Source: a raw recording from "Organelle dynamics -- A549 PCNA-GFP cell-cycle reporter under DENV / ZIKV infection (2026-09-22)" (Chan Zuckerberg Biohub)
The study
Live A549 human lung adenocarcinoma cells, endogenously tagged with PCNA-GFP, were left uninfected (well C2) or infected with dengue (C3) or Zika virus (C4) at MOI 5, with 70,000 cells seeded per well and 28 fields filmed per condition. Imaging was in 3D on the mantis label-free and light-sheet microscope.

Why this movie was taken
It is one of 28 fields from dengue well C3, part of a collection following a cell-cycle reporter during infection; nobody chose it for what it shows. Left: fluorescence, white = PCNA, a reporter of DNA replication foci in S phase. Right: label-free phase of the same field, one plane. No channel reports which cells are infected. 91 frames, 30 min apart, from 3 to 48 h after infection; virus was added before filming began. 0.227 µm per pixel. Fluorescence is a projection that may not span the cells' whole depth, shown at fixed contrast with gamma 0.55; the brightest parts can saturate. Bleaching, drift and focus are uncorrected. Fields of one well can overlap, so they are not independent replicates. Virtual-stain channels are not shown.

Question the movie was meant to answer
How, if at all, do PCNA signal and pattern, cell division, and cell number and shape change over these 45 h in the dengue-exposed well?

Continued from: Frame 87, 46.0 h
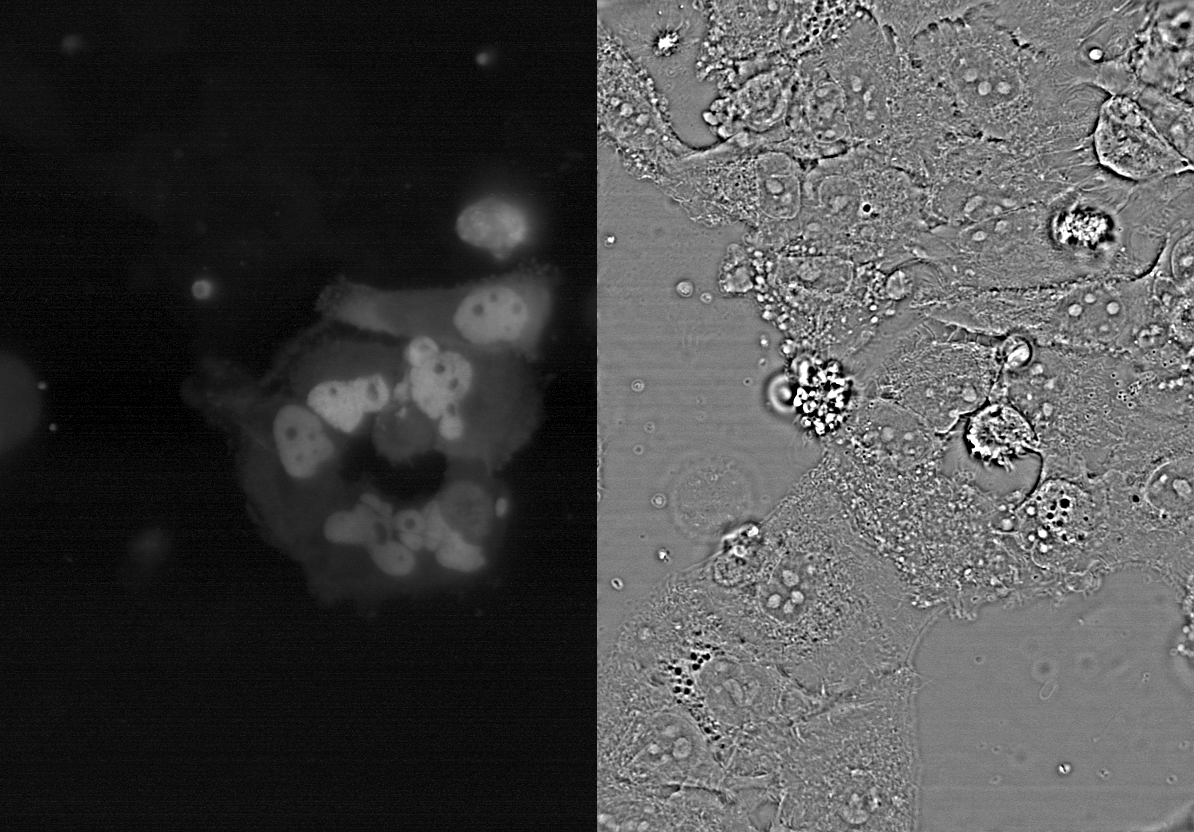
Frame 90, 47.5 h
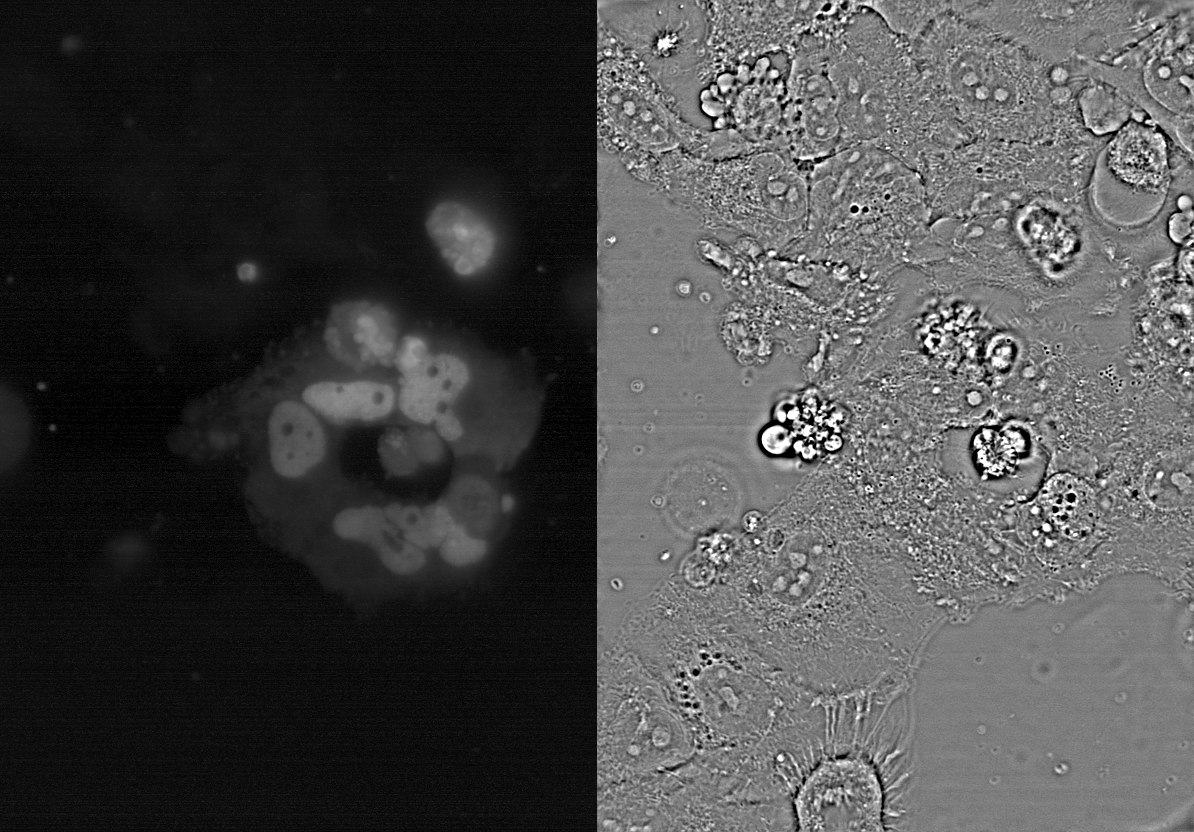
A third labelled cell dies, the surviving daughter of the 15.0 h mitosis and sister of the 42.5 h casualty. It is still spread with a smooth nucleus at 46.5 h, then collapses within half an hour into a blebbing body with a smaller, brighter nucleus. By 47.5 h it is a granular ball with irregular PCNA clumps, again fitting apoptosis. It lies against the PCNA-rich fragment shed by the 46.0 h casualty. Both sisters dying about 5 h apart hints at shared inherited stress or infection, which nothing here can identify. Five original labelled cells remain.

The unlabelled cell contracting at 46.0 h was dying rather than dividing: its granular contents condense to one side while a large clear blister swells, suggesting membrane failure. A vacuolated neighbour farther along the top sprouts rounded blebs, so damage is widening.

Even so, an unlabelled cell beside the lower open space loses its nuclear outline and nucleoli at 47.0 h and rounds up on retraction fibres by 47.5 h around a bar of dense material resembling a chromosome plate, so it is probably in mitosis. The bright pair stays granular and the three lower daughters lack foci, now about 35 h past division.

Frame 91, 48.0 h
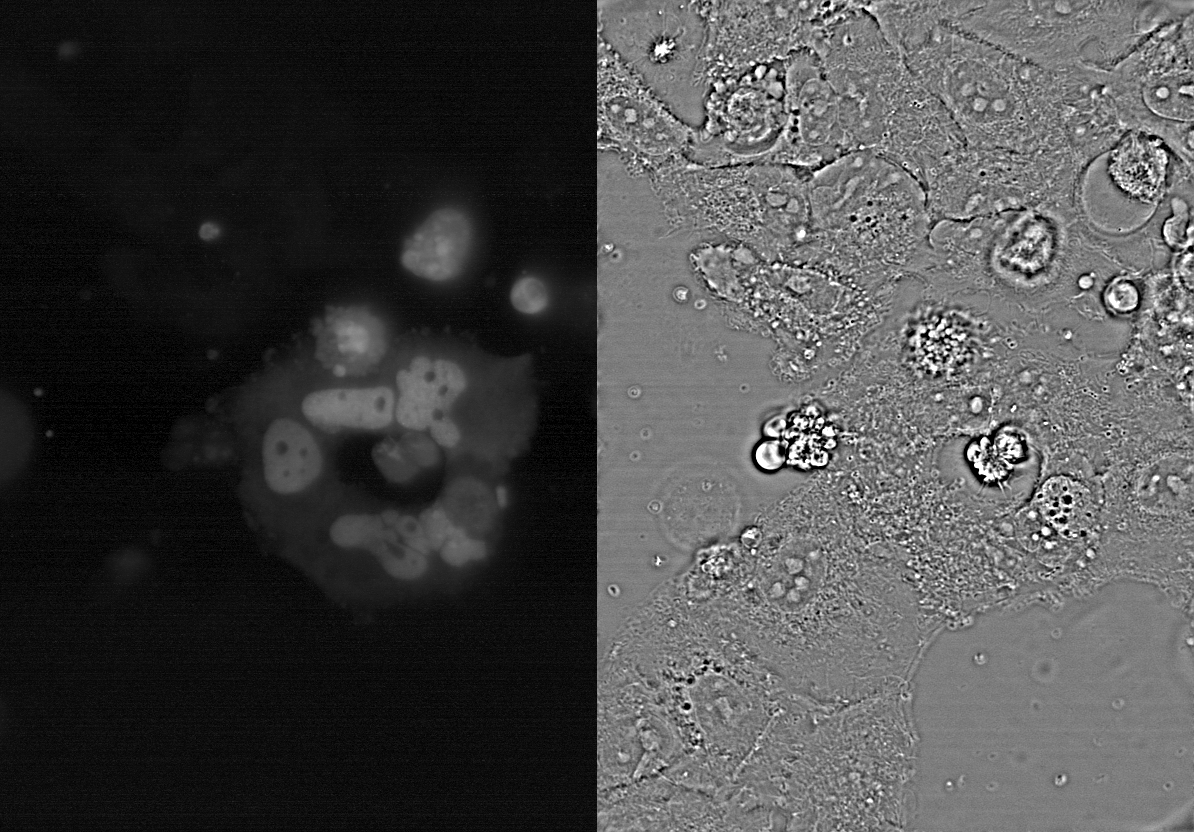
The debris of earlier deaths is moving. The PCNA-rich fragment shed by the lower daughter that died at 46.0 h, lying against the latest corpse at 47.5 h, is gone, and a similar-sized round body now lies free some distance away. It is probably the same apoptotic body come loose, though a drifting particle could look alike. Uneven PCNA remains in the latest corpse's granular core.

Other cells recover. The cell rounded beside the lower open space has respread with no clear nucleus yet. That still fits mitosis: cells in the detached cluster that had rounded with condensed chromosomes at 16.0 and 24.0 h were likewise flat half an hour later, before their daughter nuclei could be seen. The movie ends too early, and the field edge cuts too much of the cell, to confirm two daughters. The vacuolated neighbour's blebs shrink, and a frayed free-edge cell re-extends, so blebbing or retraction need not commit a cell to death.

Five labelled cells survive, down from nine at the peak, without division since about 16 h. The bright pair stays finely granular and the three lower daughters lack foci. Late death and stalled cycling of the labelled cells are clear here, but attributing them to dengue needs an infection marker and comparison with many uninfected fields.

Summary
PCNA loads onto replicating DNA, so its pattern follows each labelled A549 cell through the cycle. At 3 h, four of five labelled cells showed granular S-phase PCNA. Their foci coarsened and dispersed between about 8 and 13.5 h. After only 1-1.5 h of smooth G2, each cell entered mitosis, spilling PCNA through the cytoplasm, and all four had divided by 16 h, giving nine labelled cells. Daughters then rebuilt their nuclear PCNA pool. Only the brightest mother's two daughters visibly re-entered S, at 17-17.5 and 19-20 h. Between 23 and 24 h both lost about half their focus contrast without the coarse late-S pattern; their nuclei kept enlarging to about 33 h, and neither divided. The other daughters showed no S-phase foci. The never-replicating upper-edge cell died at 20-21 h. From about 28 h nuclei became indented or lobed, some reversibly, and vacuoles swelled and later shrank. Three more labelled cells died between 41.5 and 47.5 h, probably by apoptosis, leaving five. Unlabelled cells kept dividing through 39 h, including three in the detached cluster by 24 h, and one more was probably in mitosis at 47.5 h. The island and detached cluster spread until they met.

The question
Partly. PCNA moved from S-phase foci (3 h) through late-S clumps and mitotic dispersal (10 h) to nine labelled cells, one of them back in S (17.5 h), then to smooth or finely granular nuclei (39 and 48 h). No labelled cell divided after 16 h, and labelled number fell from nine to five; total number was not counted. Late nuclei were dented or lobed, and dying cells rounded into granular bodies (48 h). In two uninfected fields, labelled cells went on from S-phase foci to late-S clumps and mitosis after 24 h, in one beyond 40 h, while a second dengue field also lost most labelled cells. Vacuoles and curved nuclei occurred in uninfected cells too. The movie still cannot say that dengue caused the stalling and deaths: infected cells are unmarked, each condition is one well, labelled cells are few and related, and crowding, light dose or medium depletion could contribute. Bleaching and fixed focus make PCNA dimming hard to interpret.

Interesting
1. The brightest mother's daughters entered S 2-3 h apart yet lost focus contrast together within an hour, after about 6 and 4 h of S, then neither divided. Neighbouring nuclei and the phase image stayed sharp, so focus is an unlikely cause, and uninfected daughters kept foci for some 13 h. Replication probably stopped early under a shared stress. Confident of the pattern, unsure of the cause. EdU pulses, γH2AX staining and full-depth imaging, compared with uninfected cells, would test this.

2. A rounded, vacuolating body pressed the rightmost lower daughter's nucleus into a kidney shape from 28-29 h. It could be an engulfed corpse, a swollen compartment or a viral replication site. Moderately sure of the indentation, weakly of engulfment. LAMP1 and membrane labels, plus NS3 or dsRNA staining, would separate these.

3. Relatives shared fates: the two lower cells divided within an hour of each other, and both daughters of the 15 h mitosis formed and lost vacuoles together, then died about 5 h apart. Inherited cell state or infection could link them, but so could chance and shared surroundings. Low confidence. Lineage tracking across fields with a caspase reporter and a live infection reporter would test it.

